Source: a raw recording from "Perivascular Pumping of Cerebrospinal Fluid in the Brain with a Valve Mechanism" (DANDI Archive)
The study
The authors image penetrating branches of the middle cerebral artery in living mice by two-photon microscopy at two depths (0 and 100 µm), puffing air on the whiskers to study functional hyperemia, the blood-flow response to neural activity. They ask how arterial wall motion could pump cerebrospinal fluid along the spaces around these vessels.

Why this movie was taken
It is one of many such recordings, not chosen for what it shows, and may be uneventful. It is the deeper plane (100 µm, from the session name; the file's stock description says 0 µm) in a female C57BL/6JRj mouse, 80 days old. FITC dye in the blood makes vessel lumens bright, so their width reports diameter; the vessel wall and surrounding fluid are not labelled. One grayscale panel: the round profile near the centre is the penetrating artery in cross-section, with other vessels around it. Baseline 0 to 30 s, air puffs 30 to 60 s (protocol timing), no stimulus 60 to 89 s. Each of the 178 frames averages 57 raw frames (0.5 s), so heartbeat pulsation is not resolved. Contrast is fixed; motion and bleaching are uncorrected. Scale not recorded.

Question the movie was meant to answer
Does the artery's diameter change around whisker stimulation at this depth, and if so, when and by how much?

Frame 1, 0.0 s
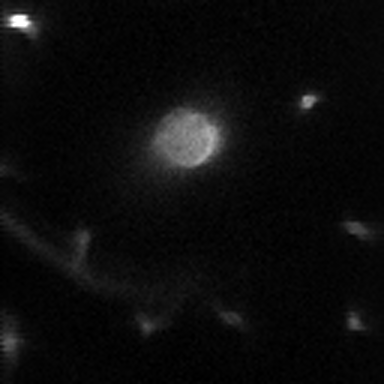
A penetrating artery carries blood from the cortical surface down to the capillaries, and here it is cut across about 100 µm deep. Dye-filled plasma marks only its lumen. Outside that, unlabelled and dark, lie the endothelium, a ring of smooth muscle, the perivascular space that holds cerebrospinal fluid, and astrocyte endfeet. Smooth muscle tone, set by intracellular calcium and myosin phosphorylation, balances blood pressure and fixes the diameter. In other work, whisker input activates barrel cortex, and signals from neurons, astrocytes and endothelium relax this muscle within a second or two. A widening lumen should then squeeze the fluid space around it, which is the pumping idea being tested.

At the start of baseline the artery is open and perfused, its lumen nearly round and spanning roughly a sixth of the field, as expected of a pressurised vessel cut almost perpendicular to its axis. Dye fills it fairly evenly because red cells, which exclude dye, blur together over the half-second average. The brighter crescent along one side is probably cell-poor plasma near the wall, or a slight tilt of the vessel. Small profiles nearby are probably capillaries, and a faint branched vessel runs partly out of focus. One frame cannot show whether tone is steady, so this width is only a starting reference.

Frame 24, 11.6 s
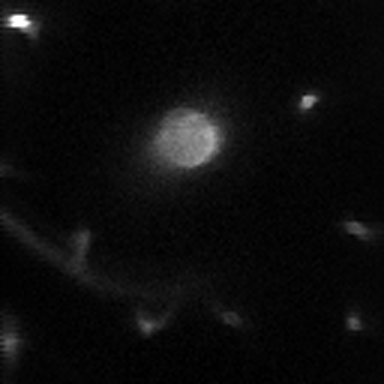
The artery is holding its diameter through the first third of baseline, so its smooth muscle tone and the pressure it opposes are probably balanced. The lumen keeps the same width and outline within the blur of its edge, and the neighbouring capillaries stay in place, so neither wall movement nor a shift of the tissue is evident. In other work, cortical arterioles in awake mice often show spontaneous vasomotion near 0.1 Hz, a cycle of about 10 s. This interval covers roughly one such cycle without a clear swing, so any vasomotion here is small, at most a few percent of diameter by eye.

Dye inside the lumen does vary: the upper part is dimmer now and the bright crescent less sharp, while the boundary stays put. This probably reflects shifting red cell and plasma distribution, though the faint bands follow the scan lines and may be partly a sampling effect. Neither indicates constriction.

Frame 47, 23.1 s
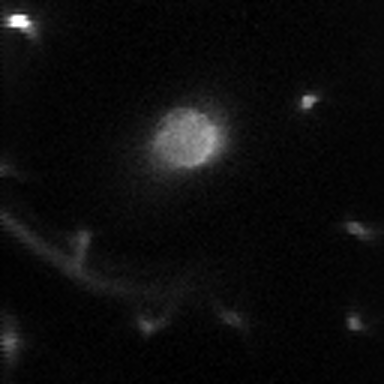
The artery probably dilates slightly on its own late in baseline, its muscle ring easing for a moment before any puff. From 11.6 to about 21 s the lumen only drifts narrower, by about 1%. It then widens by about 4 to 5% in mean diameter between roughly 20 and 23.1 s, more across its width than its height. The crescent side moves outward most, where a faint fringe appears beyond the bright edge.

This onset over two to three seconds, after 20 quiet seconds, looks more like a single event than a 0.1 Hz vasomotion cycle. In awake mice, fidgeting and other small movements drive many spontaneous arteriole dilations (PMC8802326), but neither behaviour nor wakefulness is recorded here. The branched vessel's side stub brightens by about a fifth for roughly a second at the same moment, so the tissue may have moved slightly in depth, and across a tilted artery that could contribute. The puffs have not begun, so whisker input cannot explain it.

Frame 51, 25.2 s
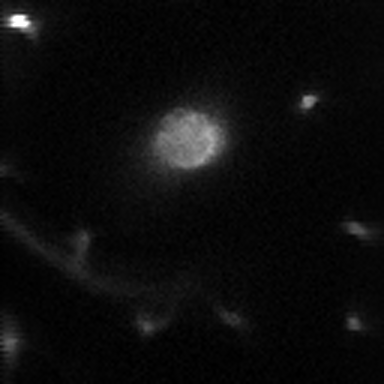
The artery's small spontaneous widening has peaked and its muscle is starting to take tone back before the puffs. The lumen is widest at about 23.6 s, and by 25.2 s it has lost roughly a third to a half of the gain, while the crescent side still sits slightly further out than before. A quick rise followed by a slower return is what a muscle ring would show after a brief dilator signal.

The branched vessel's side stub returns to its earlier brightness within about a second, while the lumen stays wider for longer. That weakens a focal shift as the sole cause, although a small movement of the animal could have produced both. Inside the artery, the upper edge stays patchy and dimmer while the crescent stays bright, probably from uneven red cell and plasma flow or scan sampling. Resting diameter therefore wanders by a few percent without stimulation, and a whisker response has to exceed that to be convincing.

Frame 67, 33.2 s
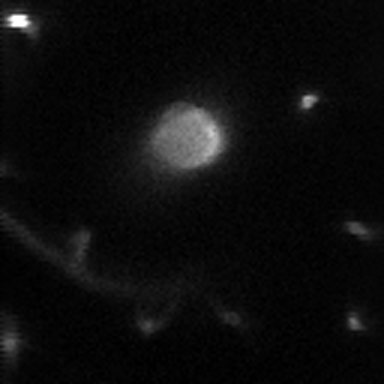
The artery has begun to dilate to the whisker puffs, its smooth muscle ring probably relaxing so that blood pressure pushes the wall outward. The small spontaneous widening had subsided by about 29 s, and the lumen held its resting size through puff onset and still at 31.7 s. By 33.2 s it is roughly 9 to 10% larger in mean diameter, a little more in height than in width, and well beyond its baseline wandering. A delay of about 2 to 3 s fits functional hyperemia, in which neural and endothelial signals lower muscle calcium, with astrocytes perhaps contributing.

The wall moves unevenly, with most of the gain along the upper and upper-left side, a moderate shift on the crescent side and little at the lower edge. Nearby capillaries stay put, so sideways tissue motion cannot explain it. Perhaps the wall yields more easily where the unlabelled fluid space is wider, or the vessel is tilted. A focal shift may contribute, and a startle response to the puff could too. Whether the widening persists will help separate these.

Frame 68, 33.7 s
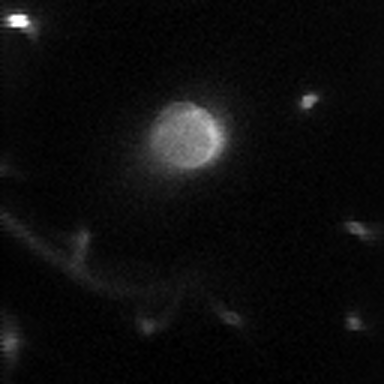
The artery is still dilating quickly, its muscle ring continuing to give way under blood pressure. In this half second the lumen gains another 3 to 4% or so in mean diameter, so the relaxation seen at 33.2 s was only part of the movement. The upper and upper-left margins again travel furthest and fill out into a smoother, rounder curve, while the lower edge hardly moves. Growth over successive frames argues against a single-frame jolt. A relaxed muscle ring under even blood pressure would tend toward a round outline, which may explain the smoothing.

The bright crescent also lies slightly further out, so the wall on that side is moving too, though less. If the unlabelled fluid space is being squeezed, this fast phase is when displacement should be strongest, but that is inferred from the lumen alone.

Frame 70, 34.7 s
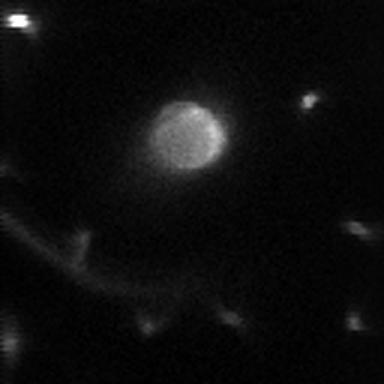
The artery is reaching its fullest dilation, with its smooth muscle probably close to maximally relaxed for this stimulus. The lumen grows by another 2 to 5% over this second and now stands about 12 to 17% above its baseline mean diameter, depending on where the blurred edge is set. Somewhat more than half of the widening had come by 33.2 s; the rest arrives more gradually, as a relaxing muscle ring approaches a new balance with blood pressure. A steady rise over 2 to 3 s fits vasodilator drive from active cortex and makes a brief jolt of the tissue unlikely.

The crescent side has moved outward along with the upper margin, and bright dye now fills what was a faint fringe. The faint branched vessel dims slightly, so the tissue may have shifted a little in depth, but similar dimming in baseline came without widening of this size. The newly opened upper-left part of the lumen is dimmer than the rest, probably because the wall slopes there or red cells are unevenly spread.

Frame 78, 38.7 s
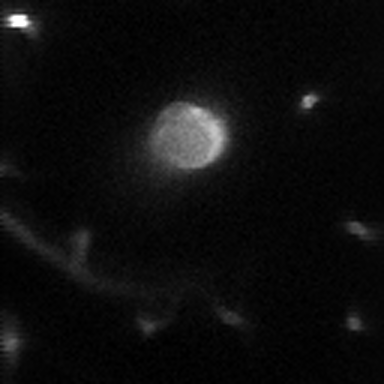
The artery's smooth muscle stays strongly relaxed, so the dilation has become a short plateau. The lumen is at its widest around 35 to 36 s, and by 38.7 s, nearly 9 s into the puffs, it has slipped by only about 1 to 2% in mean diameter. Such a time course fits continuing dilator drive, though arousal or movement could also sustain it, and an arteriole's response can outlast a brief startle. In other work, whisker puffs dilate penetrating arterioles to an early peak within about 5 s, with astrocytes adding to the response only when stimulation is prolonged (PMC9780254); nitric oxide from neurons is another candidate. This movie cannot separate them.

For the pumping idea, a nearly still wall matters: a dilated artery should displace surrounding fluid mainly while it widens, so this slow component probably drives little flow now, although unresolved heartbeat motion could continue.

The bright crescent stays broad while the outline hardly changes, again fitting plasma distribution or vessel tilt.

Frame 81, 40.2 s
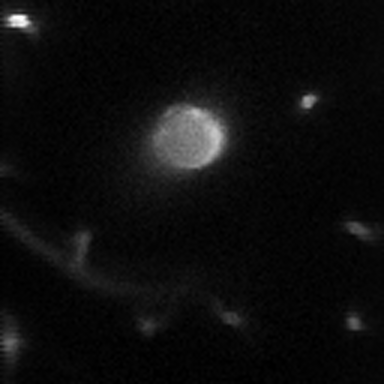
The artery has probably begun to regain a little tone while the puffs continue, its muscle ring pulling the lumen in slightly from the plateau. Over 1.5 s the lumen loses about 3 to 4% of its height and slightly less of its width by eye, most clearly at 40.2 s, but it still looks larger than at baseline. The upper and upper-left margin, which gained most during dilation, retreats most, while the lower edge stays put. That supports a wall that moves more freely on one side, though a tilted vessel could look the same.

In other work, dilation often relaxes from an early peak during sustained stimulation, as neural activity adapts and the muscle's pressure-driven tone returns. A small vasomotion swing is also possible. The branched vessel's stub narrows and a small neighbouring vessel fades, so a focal shift may account for some of the change; continued narrowing would favour real constriction. If real, this inward wall motion would make room for fluid to return around the artery.

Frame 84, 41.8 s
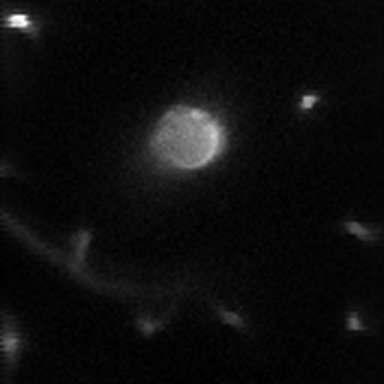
The artery's muscle ring is steadily regaining tone nearly 12 s into the puffs, so the narrowing suspected at 40.2 s is now a real constriction. The lumen loses about another 3% in mean diameter over this 1.5 s, in both height and width, and the upper, upper-left and crescent-side margins all draw in while the lower edge stays almost put. It remains clearly wider than at baseline, by roughly 6 to 11%. Shrinkage in both dimensions fits a contracting ring better than a change of focus.

The decline begins while puffs are still scheduled, so stimulus withdrawal cannot be its cause. Adapting cortical activity, fading vasodilator signals and the muscle's own response to pressure could all contribute. Because the wall moves back more slowly than it moved out, any fluid returning to the unlabelled space around the artery should do so gently.

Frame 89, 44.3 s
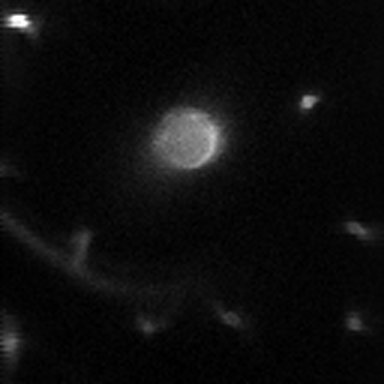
The artery's smooth muscle has regained most of its tone while the puffs are still scheduled, so the dilation is fading well before the stimulus ends. The lumen loses another 3 to 5% in mean diameter, in both height and width, and mostly before about 43.3 s, with the rate of narrowing easing by 44.3 s. The upper margin again retreats most and the lower edge stays put. The artery is now only some 3 to 6% wider than at baseline, so two thirds or more of the gain has gone.

The whole movement, a rise over 2 to 3 s followed by a return over roughly 8 s, is what would be expected if the puff train drove a strong early response that then adapted, or if onset itself caused a brief arousal. The muscle's tone returning against pressure would close the ring gradually in either case. With both dimensions shrinking steadily for 5 s, a focal shift is an unlikely main cause. Fluid could be slowly refilling the unlabelled space around the artery.

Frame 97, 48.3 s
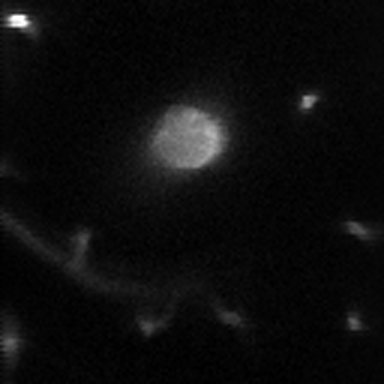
The artery begins a second dilation while the puffs are still scheduled, its muscle ring giving way again after tone had nearly recovered. The lumen continues to narrow slightly until about 46 to 47 s, when it is only about 1 to 4% wider than at baseline, then turns and widens. By 48.3 s it has gained roughly 4 to 5% in mean diameter from that low point, similarly in height and width. The upper margin and crescent side move outward, while the lower edge again stays put, the same pattern as in the first dilation.

The first response had therefore almost run its course, and this is a new relaxation more than a brief dip in a plateau. Renewed cortical drive, a change in arousal or a movement could each cause it, and the small unprompted widening near 23 s shows that this artery can dilate without a puff. The rapid onset after a slow decline looks unlike a smooth vasomotion swing. The rise is still under way, so its size cannot yet be judged.

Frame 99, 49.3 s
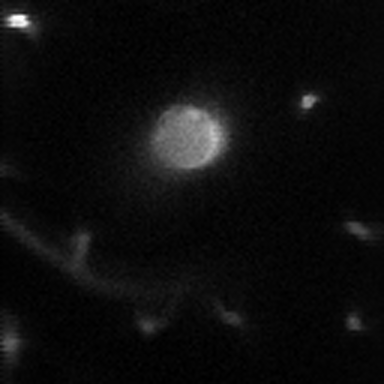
The artery is still dilating in its second response, its smooth muscle relaxing further. Over this second the lumen gains about another 3 to 5% in mean diameter, reaching roughly 8 to 13% above baseline, still short of the first dilation. The rise has now lasted about 2 s, much as the first one did, so it cannot be a single-frame flicker.

The upper-left margin fills out into a rounder curve and the crescent side moves outward, while the lower edge stays almost fixed, repeating the geometry of the first dilation. A relaxed ring settling under even pressure would probably round up in this way. That the same side yields both times points to something lasting in the anatomy, such as a wider fluid space there or a tilted vessel, and not to chance tissue motion. A thin brighter rim along the upper margin and the bright crescent probably mark cell-poor plasma near the wall. Any slow displacement of the surrounding fluid would be renewed during this outward movement.

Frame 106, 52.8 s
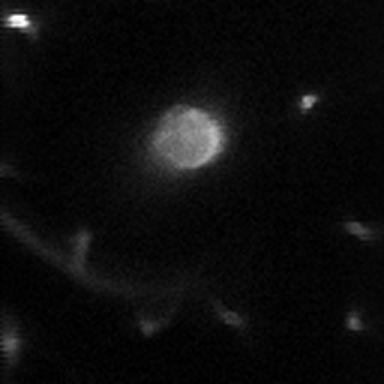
The artery has passed the peak of its second dilation and its muscle is regaining tone, nearly 23 s into the scheduled puffs. The lumen is widest at about 50 s, then narrows, and by 52.8 s it has lost about 3 to 5% in mean diameter compared with 49.3 s, leaving it roughly 5 to 8% above baseline. There is no plateau this time. The upper, upper-left and crescent-side margins draw in, while the lower edge stays put.

This rise over 2 to 3 s with a slower fall repeats the shape of the first response at a smaller size. A brief dilator signal that then clears, with pressure-driven tone closing the ring, would give that form, whether the signal came from renewed cortical drive, arousal or a movement. The upper-left margin is dimmer and flatter as it retreats, as expected for the side that has moved most. Any inward wall movement should let perivascular fluid return slowly.

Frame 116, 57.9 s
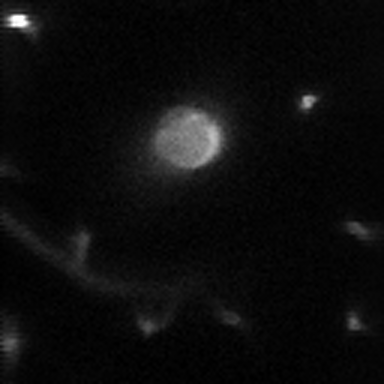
The artery's muscle has taken back most of its tone nearly 28 s into the scheduled puffs, so little of the second dilation is left. Over these 5 s the lumen narrows by another 2 to 4% in mean diameter, gradually and in both height and width, to only about 2 to 4% above its baseline mean. The upper and crescent-side margins draw in, and the lower edge again stays put.

A smooth decline lasting about 8 s since the peak fits real recovery of tone better than a focal shift, which would be expected to come and go. Because it runs almost to completion before the puffs are scheduled to end at 60 s, stimulus withdrawal cannot be its cause; adaptation of the cortical response or the end of a passing arousal are likelier. The dim upper-left band persists at every size of the lumen, favouring a sloping wall or uneven dye over local constriction. Such slow narrowing would draw in perivascular fluid only gently.

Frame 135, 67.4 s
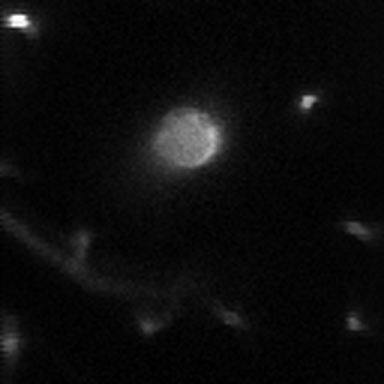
The artery shows no separate response to the scheduled end of the puffs at 60 s, because its smooth muscle had already regained nearly all its tone. The lumen narrows by a further 1 to 3% in mean diameter over these 9.5 s, most of it before about 60 s, as the tail of the second dilation. It then stays nearly flat at about 1 to 2% above the baseline mean, within the range it wandered through before stimulation. The upper margin does most of the retreating and the width falls slightly too.

In other work, dilation can persist or grow through 30 s of whisker puffs in awake mice (PMC9780254); here the drive seems to have faded during stimulation, so there was little left to withdraw. Adapting neural activity, or a response mainly to puff onset and later arousal, would both give that result. With the wall this still, slow motion is probably displacing almost no perivascular fluid.

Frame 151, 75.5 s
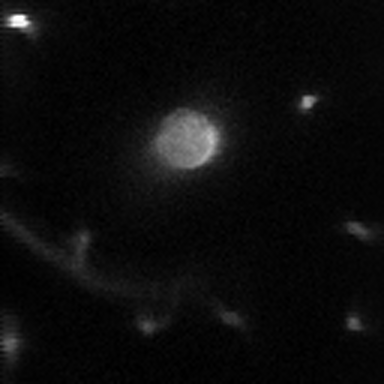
The artery's smooth muscle gains a little more tone about 10 to 15 s after the scheduled puff end. The lumen holds its size until about 70 s, then narrows gradually by roughly 2 to 4% in mean diameter by 75.5 s, in both height and width. The upper and crescent-side margins draw in, while the lower edge sits very slightly lower. The diameter is now about 1 to 3% below the baseline mean, close to the narrowest values seen before the puffs.

No residual dilation is left. A small fall of this kind could be a mild post-stimulus undershoot, slow vasomotion, or the same spontaneous wandering of tone seen in baseline; one trial cannot tell these apart. The nearest capillary shifts by far less than the upper margin, so tissue movement does not account for it, though edge blur makes the exact size uncertain. A change this slow would draw in very little perivascular fluid.

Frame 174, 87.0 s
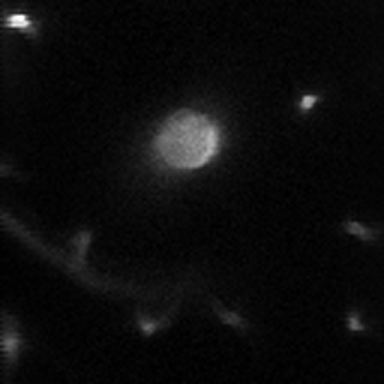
The artery's smooth muscle holds a nearly steady tone through the end of the recording, about 27 s after the scheduled puff end. The lumen drifts narrower by at most 1 to 2% over these 11.5 s, with no slow swing, so muscle contraction and blood pressure are probably close to balance again, and any vasomotion is too weak to see.

The mean diameter is about 3% below the baseline mean, at or slightly below the narrowest values before the puffs. The dilation has therefore reversed completely, and a residual relaxation is unlikely. Whether the small deficit is a lasting undershoot or slow wandering of tone, this short record cannot say.

The upper-left lumen is dimmer and its margin flatter at 87.0 s, on the side that has moved most throughout, which fits the slightly smaller lumen as well as plasma distribution or vessel tilt. Slow wall motion is probably driving almost no perivascular fluid now.

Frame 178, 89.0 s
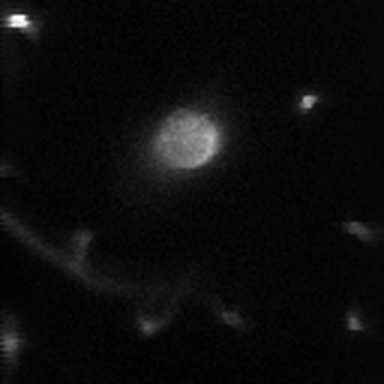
The artery's smooth muscle keeps its tone steady to the last frame, 29 s after the scheduled puff end. The lumen's upper and lower edges stay nearly put over these 2 s, and its width changes by no more than the edge blur. The crescent softens and the left side dims within that outline. Passing red cells or slight focal shifts explain this better than a wall movement.

Taken together, the recording fits a clear functional hyperemia: the artery widened by roughly 12 to 17% in mean diameter within 3 to 5 s of scheduled puff onset, recovered almost fully by about 46 to 47 s, dilated again by roughly 8 to 13% near 50 s, and was nearly back to baseline by puff end. A small widening near 23 s came without any puff. One trial therefore cannot exclude arousal, movement or spontaneous dilation as contributors, especially to the second event. Any slow pumping of perivascular fluid would have been concentrated in the brief outward movements, with slower return, but the fluid itself was never seen.

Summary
A penetrating artery sets blood flow into the cortex through its smooth muscle ring: muscle tension resists blood pressure, and dilator signals from active tissue lower that tension. Here dye-filled plasma shows the lumen, while the muscle and perivascular fluid stay unseen.

The artery kept its diameter within about 2% for the first 20 s, then widened briefly by 4 to 5% near 23 s without any puff and settled again by about 29 s. After scheduled puff onset it began to widen at about 32 s, reached its maximum near 35 s, and slipped only slightly to 38.7 s. It then narrowed steadily and was almost back to baseline by 46 to 47 s. A second, smaller dilation rose from about 47.5 s, peaked near 50 s and faded, so that little was left when the puffs were scheduled to end. The diameter stayed flat until about 70 s, then settled 2 to 3% below the baseline mean. Relaxation of the muscle followed by returning tone probably explains this sequence; any displacement of perivascular fluid is inferred.

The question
Yes, the artery dilated after whisker stimulation began. Its mean diameter rose to about 12 to 17% above baseline near 35 s, or roughly 25 to 35% in area, depending on where the blurred edge is set. The second dilation reached about 8 to 13%. By 57.9 s only 2 to 4% remained, and at 89.0 s none did. Onset at about 2 s fits functional hyperemia. Focal change cannot account for the main response: the other vessels stayed in place, and equally large changes in the sharpness of the faint branched vessel during baseline came with almost no change in the artery. One trial and unmeasured arousal still leave the share due to whisker input unproven.

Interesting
The artery dilated twice during one puff train. In two other recordings from this mouse a second dilation also appeared within the puffs, but near 48 s in one and 54 s in the other, so it recurs without a fixed delay. That favours arousal, movement or renewed cortical drive over a fixed sequence of signals. In awake mice, astrocytes strengthen a late phase of dilation during 30 s of puffs (PMC9780254), but that phase builds while stimulation lasts, whereas here each dilation fades. I am confident that the second event is real, less so of its cause. Repeated trials with neural calcium imaging, pupil and movement tracking would test this.

The wall moved unevenly: the upper and upper-left margins moved most, while the lower edge stayed almost fixed. Both dilations, and another recording of what appears to be the same vessel, show this pattern, so it is a lasting property. The fluid space may be wider or the tissue softer on that side, or the artery may be tilted. Labelling wall and fluid in image stacks would decide.

Each dilation rose in 2 to 3 s and fell over roughly 10 s. If fluid follows the wall, it would be pushed out fast and drawn back slowly, an asymmetry that matters for any valve-like pumping. This is a guess until fluid motion is tracked with the diameter.

The upper-left lumen is dimmer than the rest from the first frame to the last. Such constancy favours a sloping wall over a passing stream of red cells; my confidence is moderate, and a stack would settle it.

